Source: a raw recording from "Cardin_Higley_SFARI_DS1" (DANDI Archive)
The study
MeCP2 regulates gene expression; its loss causes Rett syndrome and its excess causes MECP2 duplication syndrome. The authors imaged the neocortex of awake, head-fixed mice to compare large-scale activity in control, MeCP2 knock-down and MeCP2 overexpression animals.

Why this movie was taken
It is one of many recordings in that comparison, a 1-min excerpt not chosen for its content, so it may be uneventful. Dorsal neocortex, both hemispheres from above; GCaMP brightens with pooled activity of many cells per pixel, and the authors corrected for blood flow. Left: fluorescence, fixed contrast, gamma 0.7. Right: dF/F against each pixel's mean in this clip, -2.9% (black) to +4.4% (white), smoothed, with dim and noisy pixels damped; grey levels are therefore relative to this minute only. Midline and rear-vein changes are likely residual blood signal; mottling is noise. 200 frames, 0 to 59.7 s, 0.3 s each (3 raw frames averaged); image subsampled, then enlarged. No motion or bleaching correction was added. Scale not recorded; the view may be rotated or mirrored. No stimulus is listed. Wheel speed is 0 throughout; the face-movement index averages 65 at 0-2 s, 44 at 2-4 s, then 14-25.

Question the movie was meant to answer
How does cortical activity vary over space and time in an awake control mouse, and does it relate to the animal's movement?

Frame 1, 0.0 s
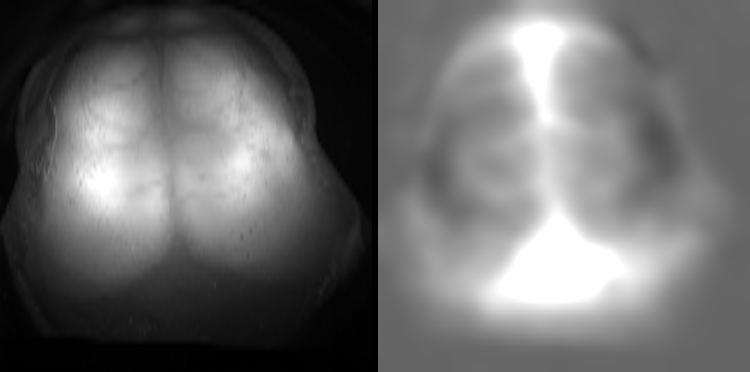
The dorsal neocortex of this awake mouse works as a pair of linked sheets, with motor areas toward the front, somatosensory areas in the middle and flanks, and visual and retrosplenial areas behind. In other studies, callosal axons couple the two hemispheres in quiet wakefulness (PMC8253780), and cholinergic and noradrenergic axons become active with whisker movement, with or without walking (PMC10238096). When neurons fire, calcium enters through voltage-gated channels and GCaMP brightens, so each pixel pools cell bodies, dendrites and axons over a few hundred milliseconds. The recording asks how this activity varies in a mouse with normal MeCP2, as a baseline for too little or too much of it.

The mouse is still on the wheel, but its face is at its most active of the minute. Much of the cortex is already in a high state: frontal, medial parietal and posterior areas sit about 1.5-2% above their averages, while the lateral flanks are near or just below theirs. The pattern is roughly mirrored, which suggests shared bilateral drive. The strongest signal follows the sagittal sinus and the rear venous confluence, so it probably reflects less light absorbed by haemoglobin than the minute's average, not neuronal firing, and it may add to the gain in cortex beside it. One frame cannot show whether the cortical pattern is tied to the face movement.

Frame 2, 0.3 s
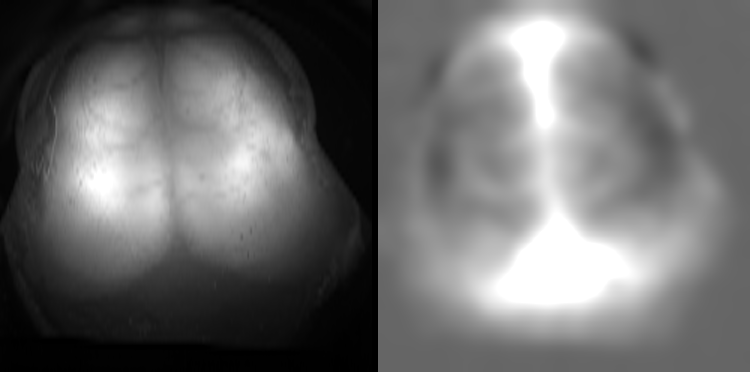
The cortex essentially holds its state across this 0.3 s. The medial parietal arcs stay about 1.5% above the minute's average in both hemispheres, and the lateral flanks, probably lateral somatosensory cortex, stay at or just below it. Posterior cortex, probably visual, looks marginally higher on both sides, but one step this small cannot be told from frame-to-frame flicker.

That the mirrored pattern survives into a second, independent frame makes random noise a less likely source. It fits slowly varying drive shared by the hemispheres, with GCaMP's decay over hundreds of milliseconds smoothing anything faster. Residual blood volume or slow bleaching, which raises early frames against the clip mean, could also contribute. The midline sinus and rear veins remain equally high, as expected if a slow vascular change dominates there. Facial movement is still high, yet no discrete burst or travelling wave accompanies it here.

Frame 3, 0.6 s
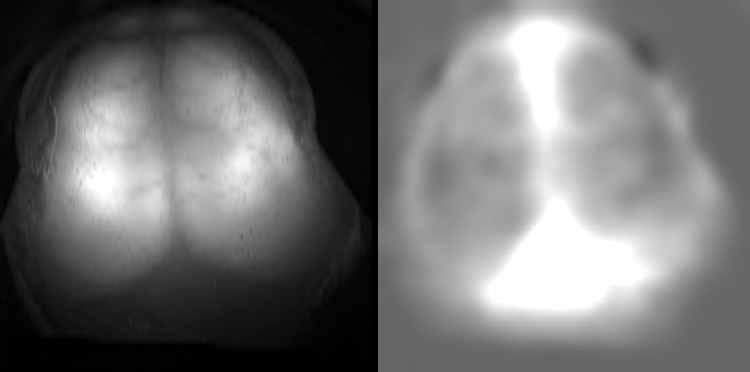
Much of the dorsal cortex becomes more active together, with GCaMP rising by about 0.8% on average in both hemispheres within 0.3 s. The gain is largest along the anterior flanks, at 1.3-1.6%, and about 0.6-0.9% in frontal, probably motor, cortex and on the lateral flanks. Central somatosensory and parietal territory gains 0.7% or less, still holding a relatively low patch in one hemisphere. The mirrored parietal arcs now stand out less because their surroundings have caught up, so that pattern was less stable than two similar frames suggested.

A near-simultaneous bilateral rise fits a shared input, such as thalamic or neuromodulatory drive with callosal coupling, rather than a wave spreading from one area. Face movement is high in this period, so an arousal-linked increase is plausible, but the two-second average cannot show which came first. The rise is fast for blood flow, yet the tissue rim and rear venous region also brighten, so residual vascular signal or a light fluctuation may contribute. Sideways brain movement probably does not, since the vessels keep their positions.

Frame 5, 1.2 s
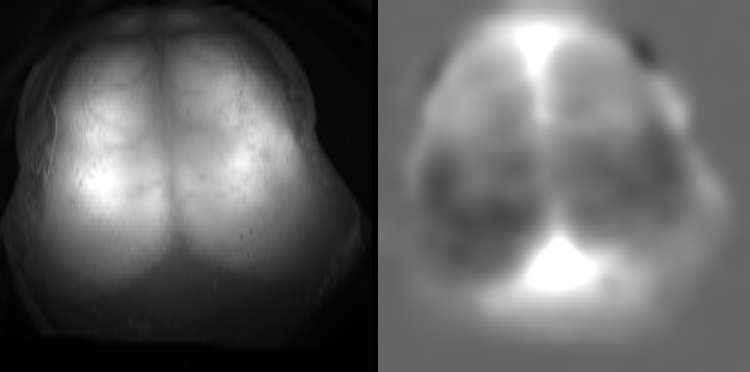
The cortex splits into a more active front and a quieter rear: the shared rise fades in parietal and probably visual territory and less in central somatosensory cortex, while frontal, probably motor, cortex stays well above its average. The drop is about 2% in parietal and 2.5% in posterior cortex, against 0.3% in front. It is largest in the first 0.3 s and deepens by 1.2 s. It is bilateral but ends lower in the posterior part of one hemisphere, just below average; the other keeps a higher posterolateral margin.

Falling spiking with GCaMP decay over hundreds of milliseconds could produce this, perhaps because shared thalamic or neuromodulatory drive weakens while motor circuits remain engaged. Facial movement is still high on average, so sustained frontal activity could accompany it, but this is a guess. A uniform dimming of the light would not spare frontal cortex.

The sinus and rear-vein signals shrink at the same time, and retrosplenial cortex between them loses about 3%, so incompletely corrected blood signal may exaggerate the posterior fall. Their quick change also weakens my earlier view that only a slow vascular drift dominated there.

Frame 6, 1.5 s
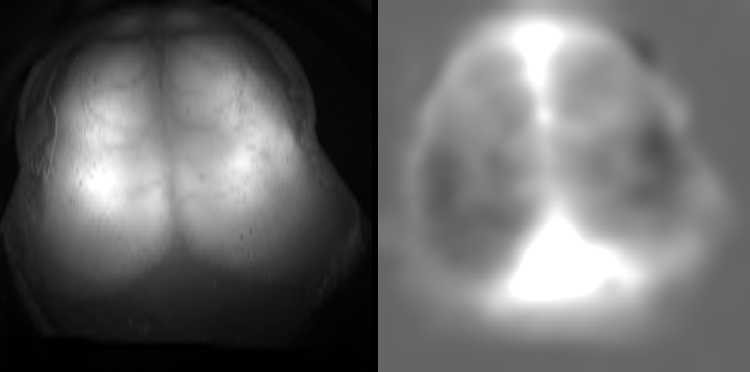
The posterior quieting partly reverses within 0.3 s: medial parietal and probably retrosplenial and visual cortex climb back toward or just above their averages, by very roughly 0.5-1%, while frontal cortex hardly changes. The lateral flanks, probably lateral somatosensory cortex, stay low on both sides, so the front-to-rear split gives way to something closer to the opening medial-high, lateral-low pattern. That return suggests brief fluctuations around a shared bilateral state, with medial parietal circuits re-engaged through thalamic or callosal input, although this is a guess.

The largest change is not in cortex: the rear venous confluence surges and spreads along the adjoining sinuses. The cortical gain is clearest beside the midline and these veins, so residual blood signal or slight brain movement during this facially active period could produce part of it. The same caution applies to the fall at 1.2 s, when the venous signal had shrunk: the two moved together both times, so less of that dip may have been neuronal.

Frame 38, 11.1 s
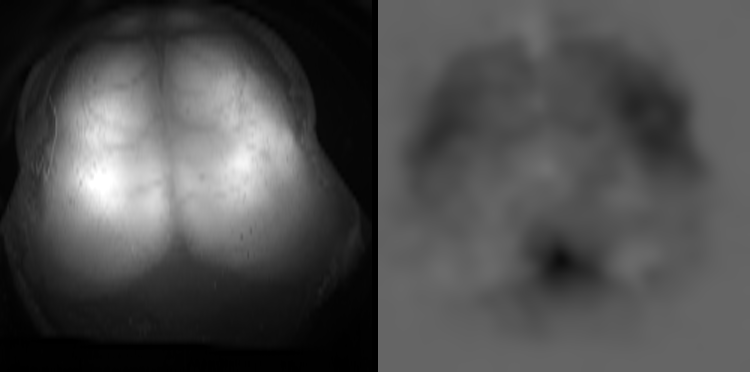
The cortex leaves its high opening state as the face calms. A second shared rise peaks at 2.1 s, about 2% above average and near 3% in one central patch. By 3.0-4.2 s most areas have dropped below average, despite brief rebounds at 3.6 and 4.5 s. The face index falls over the same seconds, from 65 to 44 to 19, which fits fading neuromodulatory drive but is a single coincidence. At 6.0 s cortex reaches about 2.3% below average, its lowest so far, with parts of frontal cortex least affected.

The calm cortex is low but not flat. At 6.6 s posterior, probably visual, cortex rebounds to about 1% above average on both sides while the anterolateral flanks stay more than 1% below. From near average at 9.9 s, both hemispheres fall together by about 1.4% until 10.8 s. By 11.1 s medial and posterior cortex has mostly recovered, while the anterolateral flanks, probably somatosensory or lateral motor cortex, stay low.

The rear venous signal stays mostly high until 4.8 s, then drops well below its average and dips and rebounds with cortex at 10.8-11.1 s. Blood signal may therefore contribute, although the flank deficit, far from those veins, is harder to explain that way.

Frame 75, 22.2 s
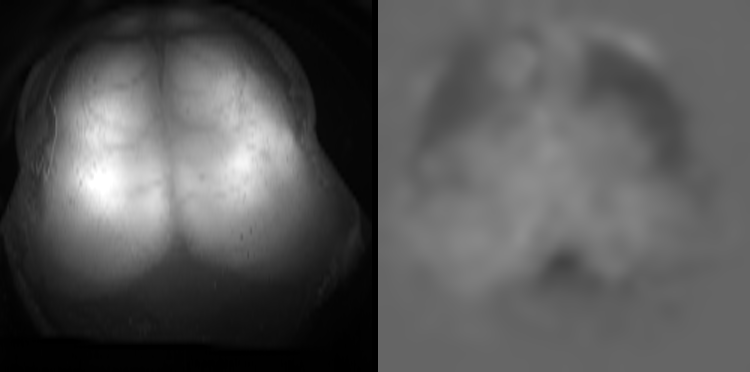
The quiet cortex moves through large, fast swings rather than resting at a baseline. At 13.8-14.1 s medial and posterior cortex surges to about 1.5-2% above average together with the rear veins, so part of that rise may be blood signal. At 20.7 s, as a trough lifts, one hemisphere holds a rounded posterior patch, probably visual cortex, about 2% above average, against roughly 0.5% across the midline. By 21.0 s it has weakened and broadened toward the midline. Activity then falls in both hemispheres, first in a central band while frontal cortex lags, reaching about 1.7% below average by 21.6 s. Between 21.9 and 22.2 s most areas rebound together to near or just above average.

The lopsided patch suggests local recurrent firing, so shared bilateral drive is only part of the picture. The trough and synchronized return may be the pooled form of slow membrane-potential fluctuations, which in other work are larger in quiet wakefulness than during whisking (PMC10263341). Facial movement stays low and running absent, so neither obviously triggers this. The midline and rear veins dip too, so blood signal may deepen the trough.

As at 11.1 s, the anterolateral flanks remain low while medial and posterior cortex is higher.

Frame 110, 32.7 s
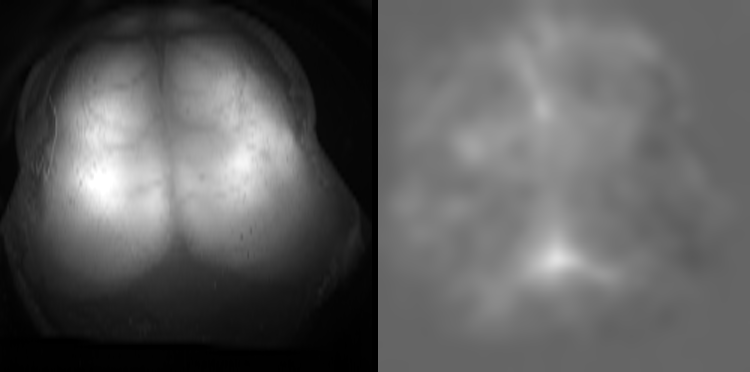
Quiet cortex produces another brief, shared surge of activity, then settles closer to its average. After a trough near 1.8% below average at 30.0 s, activity recovers; at 31.2 s medial and anterior areas are slightly low, while mirrored lateral patches, probably somatosensory cortex, are a little higher. These patches strengthen at 31.5 s to 1.1-1.5%, and by 31.8 s nearly all dorsal cortex rises to about 1-2% above average, most strongly in posterior medial, probably retrosplenial and visual, territory. Most of this is gone by 32.1 s, leaving paired parasagittal and anterolateral remnants.

Synchronous firing recruited through thalamic or callosal loops could explain the surge, with the remnants marking circuits that disengage later. Low facial movement and a still wheel suggest it was internally generated. The anterolateral deficit of 22.2 s has mostly lifted, so it was a passing state.

The rear veins surge with cortex at 31.8 s, so the posterior medial peak beside them may be partly blood signal. They are near their average at 31.5 s and low at 32.1 s, which leaves the lateral patches and the anterolateral remnants as the better evidence of firing. A second venous surge at 32.7 s brings only a modest cortical gain.

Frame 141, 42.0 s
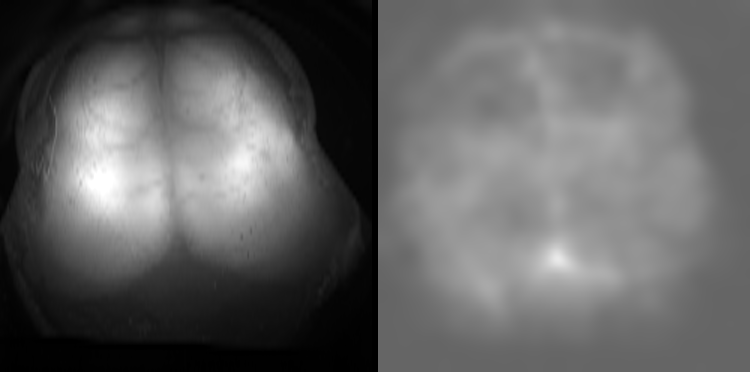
The calm cortex keeps alternating between shared lulls and recoveries, and some recoveries begin in the flanks. At 39.0 s a lateral patch, probably somatosensory cortex, rises to 1.4% above average in one hemisphere while most cortex is about 1-2% below. The opposite flank joins by 39.3 s, and by 39.6 s nearly all areas are above average while the rear veins are still low, which favours firing that spreads through callosal and corticocortical links. A mirrored pair of lateral patches at 33.9 s stays confined and no surge follows within 0.6 s, so such patches do not always recruit other areas.

From slightly above average at 40.5 s, activity falls first beside the frontal midline. By 41.1 s a medial band at about average runs between mirrored flanks that stay active. By 41.4 s all areas have fallen, with frontal, probably motor, cortex lowest at about 1% below average. Medial, posterior and lateral areas rebound within 0.3 s, and frontal patches lag. Frontal cortex, which outlasted the decline near 21 s, is now hit hardest, so these lulls probably have no fixed origin or route.

The frontal sinus rises with this rebound and the rear veins begin to, surging at 42.0 s, so blood signal may contribute. Low facial movement offers no obvious trigger.

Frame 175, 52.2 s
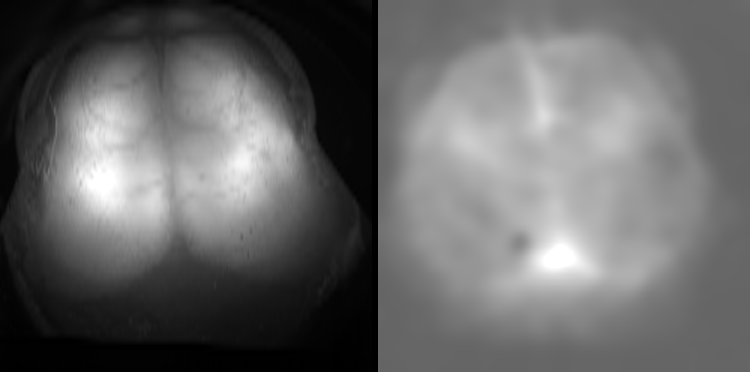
The quiet cortex is still passing through shared lulls and recoveries, with larger surges than before the last lull. At 42.9 s cortex rises steeply together with the veins, but unevenly: one lateral flank reaches 2.6% while the other stays at 0.3%. Another surge, near 2%, follows at 48.3 s. At 50.7 s mirrored lateral patches, probably somatosensory cortex, stand above quieter medial territory, then most areas settle slightly above average. By 51.6 s activity dips most in frontal, probably motor, cortex. By 51.9 s that area has recovered while posterior and lateral cortex is low, and at 52.2 s nearly all cortex is roughly 1-2.7% above average.

The low phase thus shifts from front to rear, as if circuits disengage and re-engage in sequence through corticocortical or thalamic loops, although 0.3 s steps cannot prove a travelling wave. Frontal cortex recovers first here but lagged at 42.0 s, so the order is flexible. Facial movement stays low.

The rear veins leap with the final rise, so blood signal may inflate it; paired central patches, away from the veins, favour a neuronal part. A small low spot beside the rear midline appears within 0.3 s at 48.3 s and stays. Its sharp edges point to something in the optical path, such as debris or a bubble, not local silencing.

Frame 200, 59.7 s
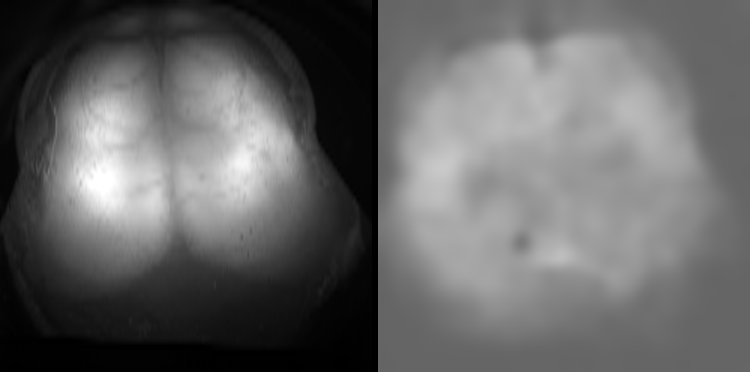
The quiet cortex reaches its largest surge of the minute and then alternates between shared low and high states to the end. At 52.5-52.8 s it averages 2.5% above its mean, with mirrored central patches, probably limb somatosensory or motor cortex, near 4%; the rear veins surge as well. At 56.4 s mirrored lateral patches, probably somatosensory cortex, reach 1.4% and 2.8% while medial cortex sits near average, and medial cortex then falls.

Posterior and lateral areas are 0.5-1% below average at 58.2 s, with frontal cortex at its average. All areas rise together by 58.5 s, stay high at 58.8 s and fall back toward average at 59.1 s. At 59.4 s the lateral patches return while medial cortex is slightly low, and by 59.7 s nearly all cortex is again about 1.5-2.7% above average.

The lateral patches brighten while the sinus and rear veins are low, which favours local firing there. A general surge follows them at 59.7 s but not at 56.4 s, so recruitment through corticocortical or thalamic loops is at best occasional. Whole-cortex swings still track the veins, so residual blood signal may contribute. The spot beside the rear midline persists through both states, supporting an optical origin. Low facial movement suggests internal generation, but two-second averages cannot exclude whisker twitches, which are often under 0.5 s (PMC10238096).

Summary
Dorsal neocortex behaves as two linked sheets. In other studies, callosal axons, thalamic input and neuromodulators coordinate their firing, which GCaMP reports as pooled calcium. At 0-2.7 s, with the face most active, cortex averaged about 1.3% above its mean; frontal and medial areas were high and the flanks near average, with a brief posterior dip at 1.2 s. As the face calmed, cortex fell to its lowest point, about 2.3% below average, at 6.0 s. Fast shared fluctuations then continued, with lulls near 10.8, 21.6, 41.4 and 58.2 s and surges near 13.8, 31.8, 42.9, 48.3, 52.5 and 59.7 s, the largest being 2.5% at 52.5 s. Beneath them the mean climbed from about -0.5% at 10-20 s to +0.7% in the last 10 s, while the face stayed calm. Frontal cortex lagged, led or dipped on different occasions, so the swings had no fixed route. Most patterns were mirrored, but some were one-sided, such as a posterior patch at 20.7 s and a lateral patch at 39.0 s. After 5 s the mean cortical signal followed the rear veins closely (correlation 0.85), so part of the shared change may be blood signal. Mirrored areas stayed correlated (0.72-0.93) after removing what they shared with the veins and frontal sinus.

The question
The movie answers the question partly. Cortical activity varies within 0.3-1 s, mostly in both hemispheres together, with changing regional patterns (1.2, 21-22.2, 31.2-32.1, 39.0-39.6, 41.1-42.0 and 58.2-59.7 s). The link to movement remains open. The wheel never turned, so running cannot be assessed. The high state fades as facial movement falls from 65 to 19, but that is a single episode and the venous signal falls too. From 4 s on, two-second averages of face movement and cortical signal are unrelated (correlation 0.04), so the movement seen at the opening is not required for the swings, although the averages could hide twitches. In another recording of this mouse the cortical signal followed running (correlation 0.84), again with a strong vessel signal. One control mouse says nothing about MeCP2's effect.

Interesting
1. The larger rear venous surges include 13.8, 23.7, 33.0, 43.2 and 52.5 s, which looks like a 10 s rhythm. Others at 38.1, 42.0, 48.3, 55.5 and 58.8 s fall between them, and the 0.1 Hz component is no stronger than expected from irregular noise. Vasomotion occupies 0.05-0.25 Hz in awake mice but is weakest in veins (PMC12361817), so confidence in it is low; irregular arousal is an alternative. Longer spectra of reflectance or calcium-independent fluorescence, alongside pupil size, would test this.

2. Mirrored lateral patches, probably somatosensory, sometimes come before general surges, as at 31.2, 39.0 and 59.4 s. Of 15 such episodes 8 were followed by a surge within 0.6 s, against about 5 expected by chance, and overall the flanks do not lead medial cortex. They could recruit other areas or follow whisker movement. Confidence is low. Lag analysis at the full frame rate with whisker video, then silencing the patches, would test it.

3. The one-sided posterior patch at 20.7 s could be local recurrent firing in visual cortex that escapes callosal coupling. Weaker imbalances favour the same side at 50.4, 54.3 and 57.6 s, so it may recur. Confidence is low to moderate. Mapping visual areas and recording spikes bilaterally would test it.

